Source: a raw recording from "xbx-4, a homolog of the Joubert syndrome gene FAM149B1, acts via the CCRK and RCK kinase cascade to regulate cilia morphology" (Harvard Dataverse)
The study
The authors examine XBX-4, the worm homolog of the Joubert syndrome protein FAM149B1, in sensory cilia. The archive holds time-lapses of GFP-tagged XBX-4 in amphid (head), phasmid (tail) and AWA (head) cilia, in wild type and in dyf-18 mutants, with kymographs and particle velocities. DYF-18 is the worm CCRK kinase.

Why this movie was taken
It is one of many recordings collected for kymographs of XBX-4 in cilia. All deposited recordings are included, both those used and those set aside, so movement should not be assumed. It shows the head of a live dyf-18 mutant. Grey is XBX-4::GFP, expressed from the xbx-4 promoter (promoter and tag order inferred from the file name); dendrites and autofluorescence may also appear. One panel, one channel, single plane; 512 x 512 px, 0.133 µm per pixel; 160 frames, 0.302 s apart, 0 to 48.0 s, each the mean of 3 raw frames. Smoothed, fixed contrast, gamma 0.5, no bleach correction; the brightest spots may clip. Probably motion-aligned before deposit, so shifting black edges and whole-image jumps may be artefacts. No stimulus is recorded; age, immobilisation and orientation are unknown.

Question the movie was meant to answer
Where is XBX-4::GFP in the amphid cilia of a dyf-18 mutant, and do any particles move along them, and if so how?

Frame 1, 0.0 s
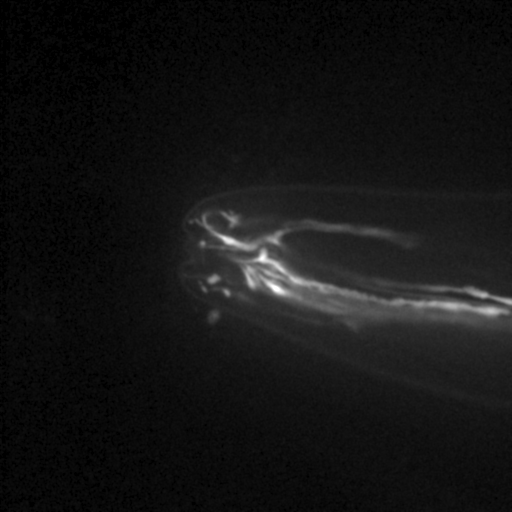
The system is the set of amphid sensory neurons in the worm's head. Each neuron sends a dendrite forward to the nose, and the dendrite ends in a cilium built on microtubules. In worm cilia generally, intraflagellar transport carries cargo outward on kinesin-II and OSM-3 at about 0.7 to 1.3 µm/s and back on dynein at about 1.1 to 1.35 µm/s (PMC3112216). DYF-18/CCRK acts upstream of the kinase DYF-5 to restrict cilium length and shape, and XBX-4 has been placed upstream of DYF-18 (PMC9391949). So the test here is whether XBX-4 still enters cilia, and travels in them, when this kinase is missing.

XBX-4::GFP is not confined to the cilia: it fills the dendrites running forward from the cell bodies, as it also does in wild-type recordings of this archive, so the dendritic pool need not reflect the mutation. It is strongest in several short rods that converge just behind the nose, probably the dendrite endings, ciliary bases and proximal cilia of one amphid. A curved process hooks around near the nose tip; it could be a misshapen cilium, as CCRK-pathway loss can cause, or a normally branched or bent one. The separate spots at the lips may be endings of other sensory neurons. The second dendrite bundle fades backward, probably as it leaves the focal plane. XBX-4 therefore reaches the ciliary region without DYF-18, but one frame cannot show whether it moves.

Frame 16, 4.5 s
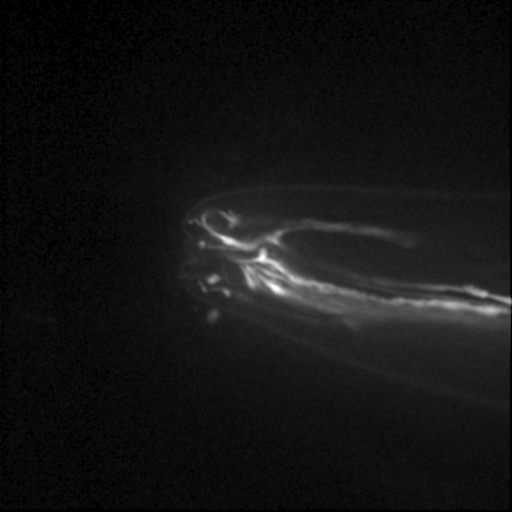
XBX-4::GFP keeps the same distribution through these 4.5 s: the rods behind the nose, the hooked process and the lip endings all hold their shape and relative brightness. The slight shift of the whole head is worm motion or its correction, not transport.

In this time a particle at typical worm IFT speeds would cover roughly 2 to 7 µm, a large part of an amphid cilium. The brightest XBX-4 patches are therefore not single trains travelling at that pace; they are more likely a standing pool, either anchored or exchanging without net change. The swellings along the dendrites also stay put, so they are probably varicosities or local accumulations rather than vesicles in transit.

This does not rule out transport without DYF-18. Faint particles could be passing through the bright pool unseen, especially where several processes overlap at the amphid tip, and a kymograph along single cilia would be the better test.

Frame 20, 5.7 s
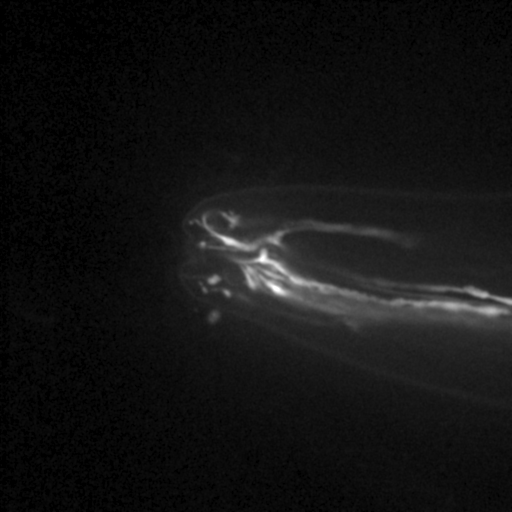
XBX-4::GFP stays where it was over these 1.2 s: the rods behind the nose, the hooked process and the lip endings do not visibly gain, lose or redistribute protein. The frames are close enough together that a particle at typical worm IFT speed would advance only about 0.15 to 0.45 µm between them, and 0.6 to 1.8 µm in all, so a bright, isolated one should be traceable. None is. The small differences among the lip endings are no larger than frame-to-frame flicker.

The dendrites give the clearest view, because their swellings are well separated. Each swelling keeps its spacing from its neighbours while the dendrites jitter together by about 0.1 to 0.2 µm, which supports the earlier reading of varicosities or local pools over moving carriers. An unchanging pattern fits either protein held in place or diffusing protein in balanced exchange, and photobleaching recovery would be needed to separate the two. Dim trains inside the crowded cilia remain possible.

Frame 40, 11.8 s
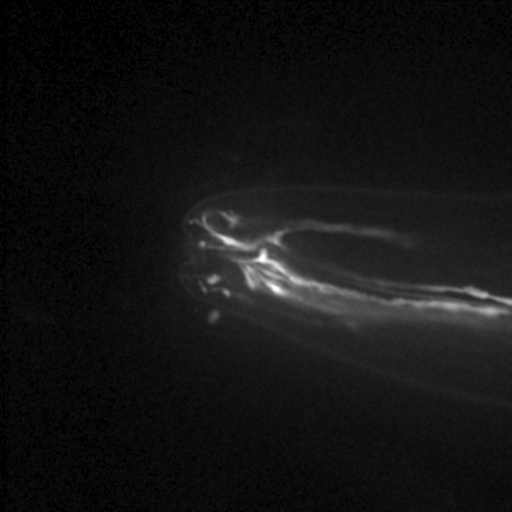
The amphid neurons hold XBX-4::GFP in the same places for another 6 s, while a slow change in focal depth alters which structures look bright. The convergence point and the isolated lip ending brighten by about a tenth as the brightest rear rod and a swelling on the main dendrites dim by about a tenth. These structures probably belong to different cells, so protein passing between them cannot explain opposite changes; a gentle tilt or depth drift of the head can.

At typical worm IFT speeds, a particle would travel about 3 to 9 µm in this time, roughly the length of an amphid cilium, yet no bright spot does. Apart from the focus trend, the ciliary-region pool shows no sign of draining or building up, so any XBX-4 entering is probably balanced by XBX-4 leaving, or much of the protein is held in place. The hooked process also keeps its curve, as expected of a stable, microtubule-supported ending rather than one growing or retracting within seconds. Faint trains inside the pool are still not excluded.

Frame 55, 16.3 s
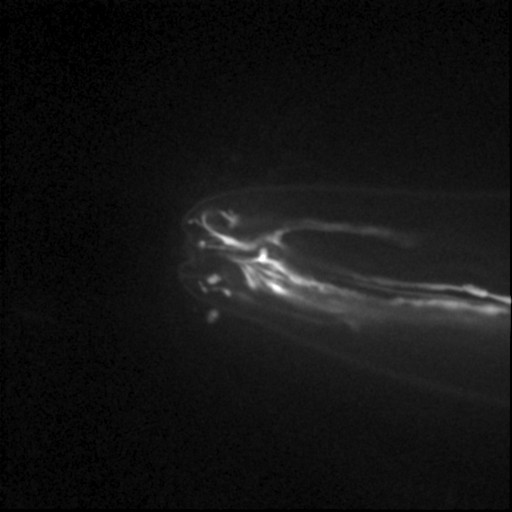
The amphid neurons keep XBX-4::GFP in the same places for another 4.5 s. The dendritic swellings hold their spacing and shape, and no bright spot travels along the rods or the hooked process.

One tiny bright point appears on a dendritic swelling in a single frame at 13.3 s and is gone 0.3 s later, with no matching spot farther along the dendrite. A carrier moving at about 1 µm/s would have advanced only about 0.3 µm and should still be nearby, so this is more likely a detector event than XBX-4 in transit.

The swelling beneath it is unchanged just afterwards, which again suggests a local pool held in the dendrite, whether by anchoring or by balanced exchange. In the last 0.3 to 0.6 s the main dendrites fade and swing by about 0.2 µm relative to the nose, while the rear rod briefly brightens. This is probably a small head movement or its correction that shifts the focus. Without DYF-18, XBX-4 still occupies dendrites and endings, but no directed movement is visible here; dim trains within the overlapping cilia remain untested.

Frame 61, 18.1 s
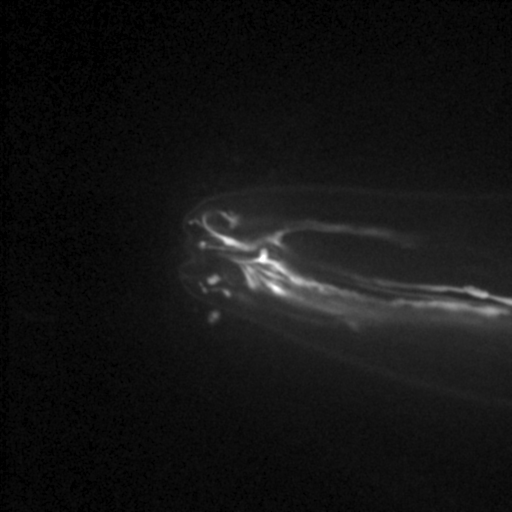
The amphid neurons show no lasting redistribution of XBX-4::GFP over these 1.8 s. The main dendrites, displaced by about 0.2 µm relative to the rods at the start, swing back and regain their brightness, so the fading just before was focus rather than lost protein. No bright spot leaves a dendritic swelling or passes between them, though a vesicle carrier at about 1 µm/s would cover nearly 2 µm.

The steady pattern does show where the protein sits. XBX-4 is strong in the rods, roughly 8 to 14 µm behind the nose, and much weaker just ahead of the point where they converge. Wild-type amphid channel cilia are about 7 to 8 µm long, so the rods are probably dendrite tips, ciliary bases and proximal cilia, and the dim stretch may be where distal segments run. XBX-4 could be scarce there, or the cilia could be short or out of focus; without a ciliary marker, this cannot be assigned to the loss of DYF-18.

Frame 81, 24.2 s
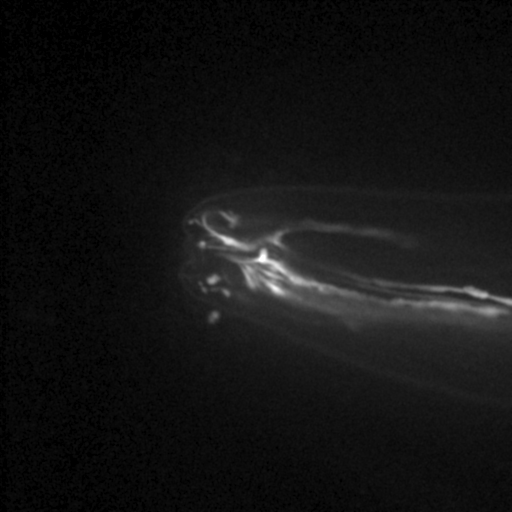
The amphid neurons keep XBX-4::GFP in the same places, but the slow focus trend continues over these 6 s. The rear rod, a swelling on the main dendrites and the faint lobe beside them dim by roughly 10 to 20%, while the isolated lip ending brightens by about 13%. Bleaching alone could not brighten anything, so a gentle depth or tilt change of the head is the better explanation, and no net transport is needed.

The most useful structure is a thin, straight process, about 4 µm of it lying clear of its neighbours, that runs forward to one of the spots I grouped as lip endings. It is probably a single cilium with XBX-4 dim along the shaft and concentrated at the tip, although a spot from another neuron could simply overlap it. A train at typical IFT speed would cross this stretch in about 3 to 8 s, yet no bright particle is seen travelling along it and the tip stays within a few percent of its brightness. XBX-4 at the tip is therefore probably held there or exchanging in balance. Very dim trains could still escape notice.

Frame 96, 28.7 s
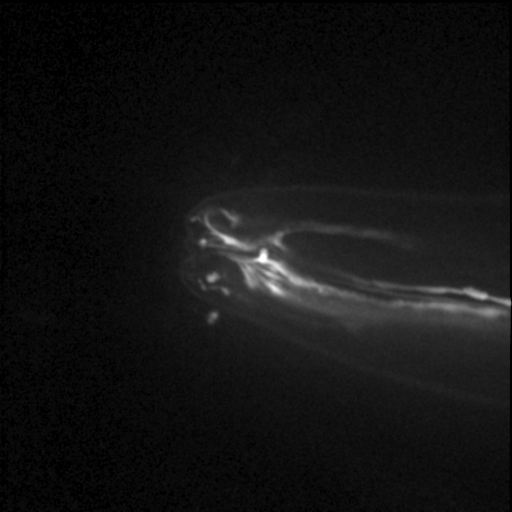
The amphid neurons again keep XBX-4::GFP where it was over these 4.5 s, and no bright spot travels along the dendrites, rods or endings. In the last frame the head twists slightly or is realigned: the nose endings shift by up to about 0.3 µm one way and the dendrites by up to about 0.2 µm the other, while the rods between them hardly move. Cargo would move along its own process, not swing with it.

The hooked process now gives a second test, because several micrometres of its curve lie clear of other endings. XBX-4 is strong in its thicker, rearward part, dimmer around the bend, and slightly stronger again in the uneven, broadened end. A train at typical IFT speed would round the bend in roughly 3 to 10 s, yet no bright spot advances along it and the end does not fill. This graded pattern probably reflects process thickness and local retention more than cargo in transit, though very dim trains would be missed.

The brightest point, near where the rods converge, is clipped, so a modest gain or loss of XBX-4 there could go unseen.

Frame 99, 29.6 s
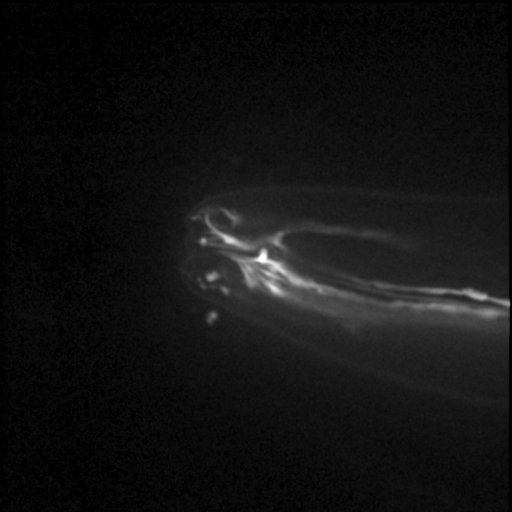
The amphid neurons show no redistribution of XBX-4::GFP over this 0.9 s. The rods, hooked process and lip endings keep their pattern. The nose endings and the dendrites swing a further 0.1 µm or so in opposite directions about nearly still rods, which is a small head twist or its realignment. A particle at typical worm IFT speed would advance about 0.5 to 1.4 µm along its own process, yet no bright spot moves along the exposed hook or the straight process. The interval is too short, and the endings too unsteady in it, to exclude infrequent trains.

The large swelling on the sharpest dendrite adds a clue: it is about 3 µm long, much longer than a typical transport vesicle, and keeps its shape. It is therefore more likely a widened stretch of dendrite, or two overlapping processes, than one carrier. A larger volume of cytoplasm could make XBX-4 look concentrated there without any specific anchoring; a cytoplasmic marker would be needed to tell.

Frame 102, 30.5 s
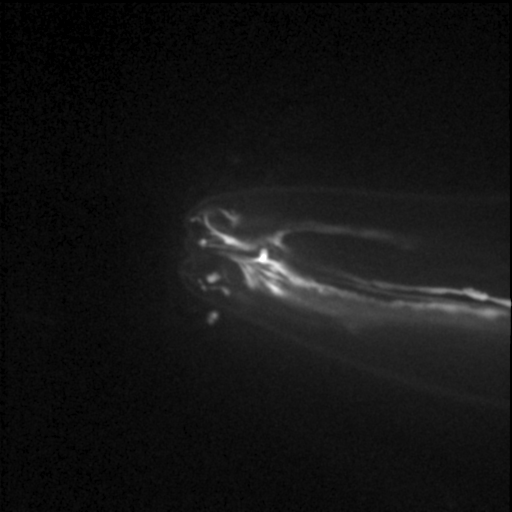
The amphid neurons again show no visible redistribution of XBX-4::GFP. Together with the previous 0.9 s, this makes 1.8 s of observation in which a particle at typical worm IFT speed would advance about 0.9 to 2.7 µm. No bright spot makes such a run along the straight process or the exposed hook, and the presumed ciliary tip neither gains nor loses protein visibly.

The endings on both sides of the nose, including the hook and the straight process, start to swing back by about 0.1 to 0.2 µm while the rods behind them barely move. This is probably the nose relaxing from a slight flex, or imperfect motion correction, because cargo would move along its own process rather than shift with neighbouring endings. XBX-4 thus still looks like a standing pool without DYF-18, though this short window leaves dim or infrequent trains possible.

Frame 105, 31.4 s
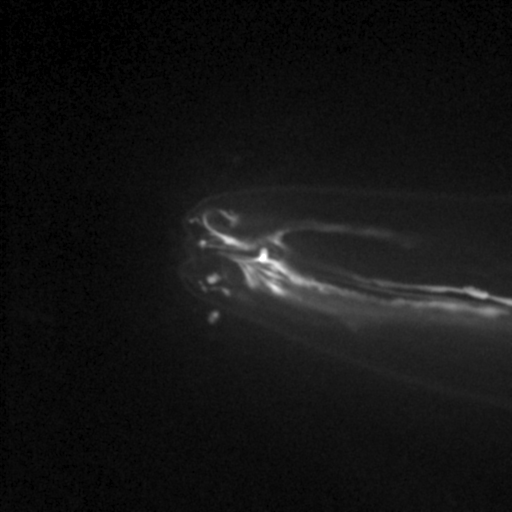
The amphid neurons keep XBX-4::GFP in place for another 0.9 s, bringing the closely followed stretch to 2.7 s. An IFT train would by now have covered about 1.4 to 4 µm, up to the whole exposed length of the straight process, yet no bright spot travels along it and its presumed tip does not brighten. The bend of the hook looks slightly more continuous with its broadened end as the nose settles back, probably from a small tilt or focus change, which favours one curled process over two overlapping ones.

The dendrites swing back together by about 0.2 µm and their swellings keep their spacing. In worm sensory dendrites, dynein typically carries vesicles toward the ciliary base, along microtubules whose minus ends point that way, whereas IFT runs mainly within cilia. The dendrites therefore show no bright carriers, but say little about IFT itself.

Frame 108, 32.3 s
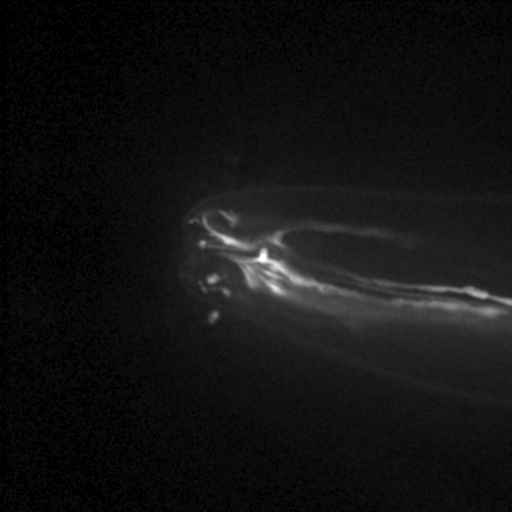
The amphid neurons still show no net movement of XBX-4::GFP, which extends the closely sampled stretch to 3.6 s. A train at typical worm IFT speed would have covered about 1.8 to 5.4 µm, yet no bright spot runs along the straight process or around the hook, and neither end visibly fills. This strengthens the case against frequent, bright trains, but not against dim or rare ones.

The lip endings keep their shape and spacing as well. They are compact, about 1 to 2 µm across, and several lie well apart from the amphid, so they probably belong to labial or cephalic sensory neurons, which also have cilia. XBX-4 would then be retained in several ciliated cell types without DYF-18. Because so little of each process lies in this plane, however, their steadiness says little about transport: cargo moving through the focal plane could exchange without leaving a visible track.

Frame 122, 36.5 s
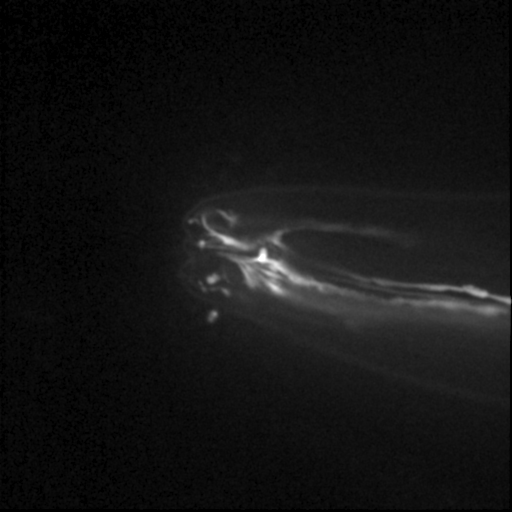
The amphid neurons keep XBX-4::GFP in the same places for another 4.2 s, with the slow focus trend still running: the isolated lip ending brightens by about 8% while the rods and a swelling on the main dendrites dim by about 5 to 10%. The dendrites and the isolated lip ending shift by up to about 0.2 µm, with the head or its realignment, and no bright spot leaves a swelling or runs along the straight process or the hook.

The large swelling on the sharpest dendrite now limits the explanations. A freely soluble protein generally diffuses several µm²/s in cytoplasm, so a local excess across 3 µm should even out within a second or so. This swelling has lasted the 36.5 s so far, so it is probably either a wider stretch of dendrite holding more cytoplasm or a site where XBX-4 binds, not a passing surplus.

The absence of visible trains still cannot be blamed on losing DYF-18: wild-type recordings of this archive show no obvious bright trains either, so dim ones could be hidden by the standing pool in both.

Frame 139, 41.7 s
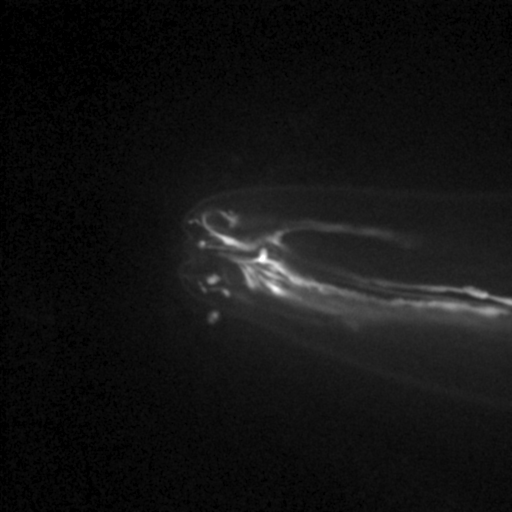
The amphid neurons keep XBX-4::GFP in the same overall places, and no bright spot travels along the straight process or around the hook. A train at typical IFT speed would have covered about 2.6 to 7.8 µm in these 5.2 s.

Until 41.4 s the slow focus trend runs on: the isolated lip ending reaches its brightest and sharpest so far and the rods their dimmest. Then, in the last 0.3 s, the trend reverses abruptly. The rods behind the nose and a faint lobe beside the dendrites become clearer, while the isolated lip ending loses about a fifth of its brightness. These structures probably belong to different cells, so XBX-4 passing from one to another cannot explain the opposite changes. A sudden tilt or focus shift of the head is more likely. The second dendrite bundle also becomes a little clearer toward its faint rear end, which weakly supports the earlier reading that it leaves the focal plane there rather than ending.

Small brightness differences between endings therefore cannot be read as XBX-4 loading or unloading. Without DYF-18 the standing pool persists, and dim trains remain possible.

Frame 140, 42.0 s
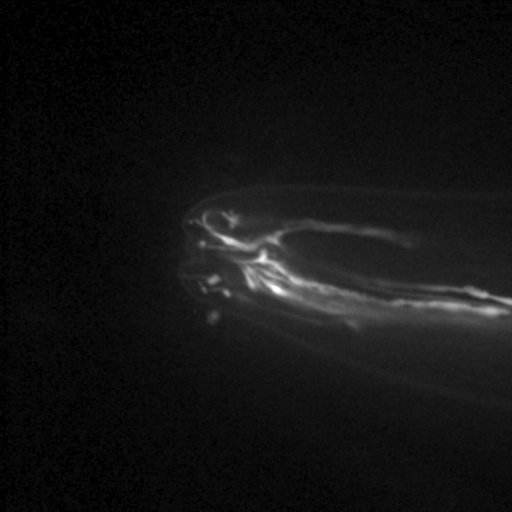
The head tilts or changes depth slightly in this 0.3 s, bringing different parts of the sensory neurons into focus; XBX-4::GFP itself probably does not redistribute. The second dendrite bundle becomes sharper along its rear part and visible about 1 to 2 µm farther back, the lobe beside the main dendrites sharpens, and a thin process appears alongside the rods. Meanwhile the convergence point, the straight process with its presumed tip, and the isolated lip ending all dim.

Transport would need several µm/s to extend the bundle this fast, well above typical IFT or dendritic dynein speeds, and could not change separate cells in the same instant. The bundle therefore probably continues out of the plane, as suggested earlier. The thin process may be another neuron's dendrite, perhaps leading to the lobe, so XBX-4 occupies more processes than one plane reveals. Dimming of the straight process also weakens it as a transport test from here on.

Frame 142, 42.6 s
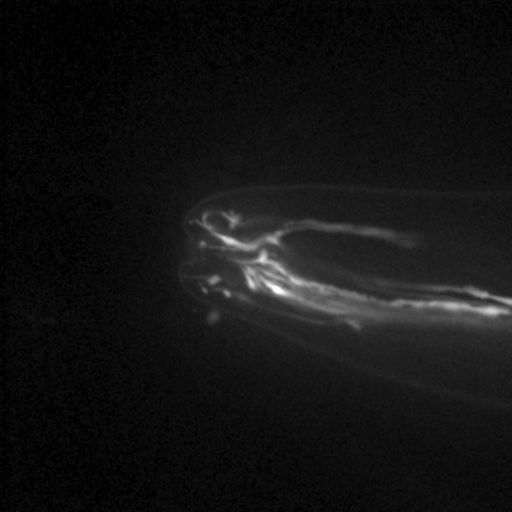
The head continues its slight tilt or depth change, so more of the sensory neurons' processes come into focus, with no sign that XBX-4::GFP itself is being transported. The isolated lip ending fades further while the lobe beside the main dendrites sharpens, the same opposite trend in separate structures as before.

The thin process beside the rods can now be followed more continuously for roughly 10 µm back toward the lobe. This supports the guess that the two belong together, perhaps as one neuron's dendrite and a swelling on it, although a chance overlap remains possible. The second bundle's faint rear end looks slightly frayed, as expected if several dendrites leave the focal plane at different depths.

A train at typical IFT speed would advance only about 0.3 to 0.9 µm in this time. No bright spot does so along the hook, and the dimmed straight process is now a poor test.

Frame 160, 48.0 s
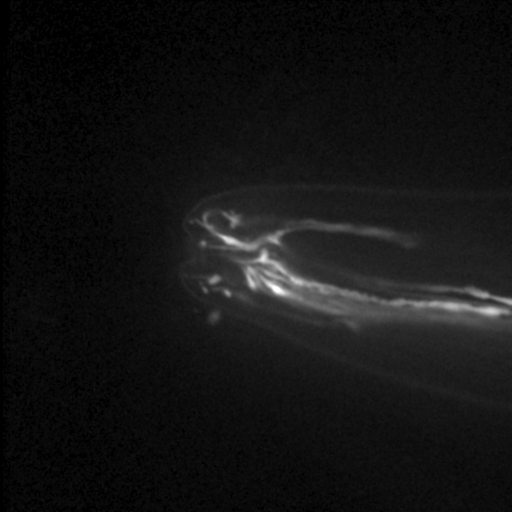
The head drifts slightly back in focal depth, while XBX-4::GFP itself shows no net redistribution. The lobe beside the main dendrites fades by about a third, mostly after about 44 s, and its thin process by about a seventh, as the presumed tip of the straight process and the convergence point regain only a little brightness and the isolated lip ending hardly changes. This partly reverses the abrupt change near 42 s, which strengthens the focus explanation over XBX-4 loading or unloading. The joint fading fits the lobe and process belonging to one neuron, but shows only that they lie at similar depth.

A train at typical IFT speed would cover about 2.7 to 8.1 µm in these 5.4 s, yet no bright spot runs along the hook or the straight process.

Over 48 s without DYF-18, XBX-4 therefore occupies dendrites and probably ciliary regions as a persistent pool, with no directed movement clearly visible. Imaging single cilia in dyf-18 and wild type, with a known IFT marker in the same cell, would be needed to detect very dim trains and to link any lack of movement to the kinase.

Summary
Amphid neurons send dendrites to the nose, where each ends in a microtubule-based cilium. In worm cilia generally, IFT carries cargo out on kinesins at about 0.7–1.3 µm/s and back on dynein at about 1.1–1.35 µm/s (PMC3112216). In this dyf-18 mutant, XBX-4::GFP fills dendrites, as it also does in wild-type recordings, and forms a persistent pool in converging rods behind the nose (probably dendrite tips, ciliary bases and proximal cilia), a hooked process and scattered lip endings. From 0 to 48.0 s no bright particle visibly moved along them.

The slow changes are best explained by focus. From 0 to about 41.4 s the convergence point, the presumed tip of the straight process and the isolated lip ending brightened steadily (the last nearly doubled), while the brightest rod lost over 40% and a lobe beside the dendrites also dimmed. Between 41.4 and 42.6 s all of this reversed abruptly and went past the starting state, then drifted slightly back. By 48.0 s the pattern closely resembled 0.0 s. That return argues that little of the mid-movie dimming was bleaching, and that XBX-4 was not permanently redistributed. Brief swings of 0.2–0.4 µm near 16–17 and 29–30 s were head movement or its correction.

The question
Partly answered. XBX-4::GFP occupies the dendrites and probably the ciliary bases, proximal cilia and some ciliary tips without DYF-18. Without a ciliary marker, the base and segments cannot be assigned firmly.

I saw no discrete directed particles. Kymographs along the straight process, exposed hook, rods and dendrites show standing bands. The steadier stretches are the strongest test: trains at 0.8 µm/s adding about 10% to the local signal every 10 s or so should have stood out on the straight process and hook, and none did. The foremost rod shows a very weak rearward bias near 1.2 µm/s in two of four steady stretches, but it is near the noise, its speed changes a few tenths of a micrometre away, and it resolves into no tracks; it is at most a hint of dim retrograde movement. No velocity can be given. Two wild-type heads show no clear bright trains either, so the lack of visible transport cannot be attributed to losing DYF-18.

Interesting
1. The hooked process curls through several micrometres, ends in short uneven points and keeps its shape. It appears to continue from the second dendrite bundle, and could be a misshapen or overlong cilium caused by loss of DYF-18, or a normal branched ending; a wild-type head also shows branched processes near the nose. Confidence is low. Test: mark cilia and single neuron types, compare with wild type, and rescue DYF-18.

2. A lasting, roughly 3 µm dendritic swelling could be wider cytoplasm, overlapping processes or an XBX-4 binding site. I am confident that it persists, not of its cause. Test: co-express a cytoplasmic marker, measure the signal ratio, and photobleach the swelling.

3. XBX-4 looks weak ahead of the rods' convergence, yet a thin process ends in a brighter spot. This could mean exclusion from distal segments with retention at some tips, or merely focus and overlap: the weak stretch and the spot both brightened with the focus drift. Confidence is low. Test: image z-stacks with basal-body, axonemal and tip markers in wild type and mutant, and photobleach single tips.

